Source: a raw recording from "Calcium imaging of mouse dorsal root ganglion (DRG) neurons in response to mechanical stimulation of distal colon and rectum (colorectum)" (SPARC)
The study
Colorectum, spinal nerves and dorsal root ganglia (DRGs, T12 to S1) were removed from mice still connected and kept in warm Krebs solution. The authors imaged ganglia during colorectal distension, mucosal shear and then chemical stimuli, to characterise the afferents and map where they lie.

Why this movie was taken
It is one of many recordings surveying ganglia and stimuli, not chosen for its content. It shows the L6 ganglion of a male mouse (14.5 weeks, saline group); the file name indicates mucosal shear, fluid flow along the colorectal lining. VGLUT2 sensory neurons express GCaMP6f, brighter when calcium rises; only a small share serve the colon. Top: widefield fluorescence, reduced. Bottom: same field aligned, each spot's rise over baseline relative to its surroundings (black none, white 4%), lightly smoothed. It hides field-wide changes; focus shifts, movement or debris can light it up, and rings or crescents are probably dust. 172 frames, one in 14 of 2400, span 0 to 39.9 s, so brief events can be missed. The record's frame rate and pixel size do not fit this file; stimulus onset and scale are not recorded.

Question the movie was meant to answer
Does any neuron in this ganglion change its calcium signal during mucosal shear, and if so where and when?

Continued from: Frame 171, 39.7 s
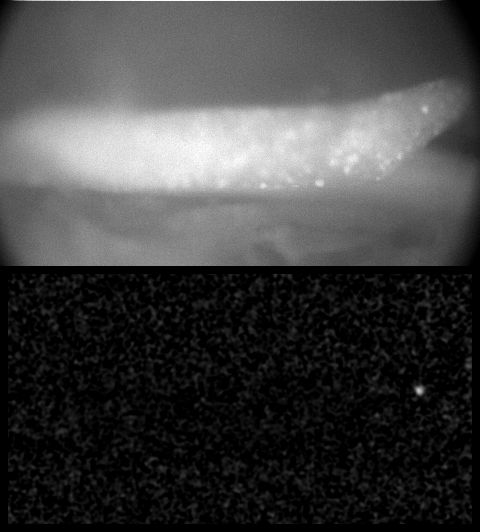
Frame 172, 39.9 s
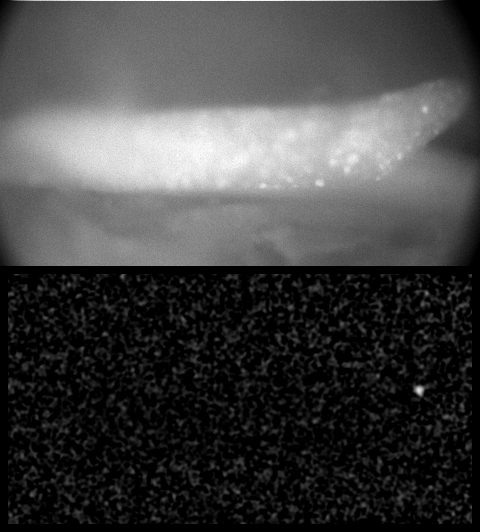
The sixth candidate, in the tapered end, still holds raised calcium as the recording ends, so this neuron is probably still firing or has only just stopped. Its GCaMP6f signal stays compact and in place at about 3.5%. It may be slightly stronger than at 39.7 s, but this last frame is noisier and the difference is uncertain. The faint brightening at the tapered tip's edge disappears while this spot persists, so the two do not share a cause. Nearby somata keep their sharpness, so a focus change is unlikely, but no decay is recorded and no distinct soma is resolved beneath the spot.

The neighbouring third candidate stays quiet, which supports the view that it has cleared its load. The movie therefore shows three convincing, separately timed responders (about 19 to 38 s in the tapered end, 21.5 to 29.5 s near the tapered tip and 25.5 to 32 s in the thick end) and a probable fourth cut short. Whether shear or spontaneous activity drove them cannot be decided without stimulus times.

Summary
The L6 ganglion houses sensory somata whose calcium rises when spikes arriving from peripheral endings open voltage-gated channels; pumps and buffers then restore rest. Most cells stayed quiet. Until about 19 s signals were mostly near 1%: a loose patch in the hazy middle, on and off from 3 s (until 25 s), probably out-of-focus neurons; a tiny site beside the brightest marginal soma that flashed for about half a second at 4.7, 7.5, 10.0, 13.0, 16.5, 18.0 and 21.5 s, probably a small neuron; and an ambiguous marginal spot near 16 s.

From 18.7 s, after a small transient at 17 to 18 s, a small soma in the tapered end loaded with calcium. It saturated the map by about 20.1 s, held a plateau of 6 to 8% in fluorescence until about 28 s, then declined unevenly to a trace by 39 s. A dim soma near the tapered tip rose from 21.7 s and peaked at 23.6, 24.7, 25.9 and 28.2 s, as repeated short bursts would. A source in the thick end rose from 25.4 s, peaked near 2.7% at 27 s and cleared by about 32 s. Beside the first soma, another signal flickered at 36.2 to 37.1 s, returned at 38.5 s and was still raised at 39.9 s.

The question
The movie answers this partly. Yes, neurons changed their calcium signal: a soma in the tapered end (about 19 to 38.5 s), one near the tapered tip (21.5 to 29.5 s) and a probable out-of-focus neuron in the thick end (25.5 to 32 s). A fourth, beside the first, is probable but unfinished (36.2 to 39.9 s). Their separate time courses, and a tissue drift too small to produce them, argue against movement. The hazy-middle, tapered-tip and unfinished sites also brightened in a distension recording of this ganglion at the same focal plane, which makes a colonic origin plausible. Without a stimulus time, the movie cannot show that shear drove them. Brief or field-wide responses could be missed, and the times carry the uncertain frame rate.

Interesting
1. The responders differ in pattern: one stayed loaded for about 20 s, one gave repeated peaks about a second apart, one rose once and took about five seconds to clear. In such somata GCaMP6f usually recovers within 1 to 2 s of a spike [PMC6513768], so the slow declines suggest continued low-rate firing, though different calcium clearance is possible. Recording spikes from the same axons would separate these.

2. The long-lasting soma was silent during distension recorded at the same focal plane. Mucosal afferents respond to shear but not distension [PMC6513768], so it could be one. I am unsure, because a spot within about half a soma-width brightened during distension at another focal plane, and spontaneous firing is possible. Repeated shear with marked onsets would test it.

3. A neighbour about one soma-width away became active as the first soma emptied. Coupling through satellite glia seems unlikely: no dye coupling was found from neurons in 3-month-old mice [PMC9916822], about this animal's age, although glial coupling rises after colonic inflammation [PMC4602093]. Separate receptive fields or chance fit better. Repeated recordings with and without gap-junction blockers would test it.

4. The brightest somata showed no clear response. They may simply express more reporter, serve other organs, or hold high resting calcium that limits further brightening. Potassium depolarisation, a calcium-insensitive reference marker and retrograde tracing from the colon would distinguish these.

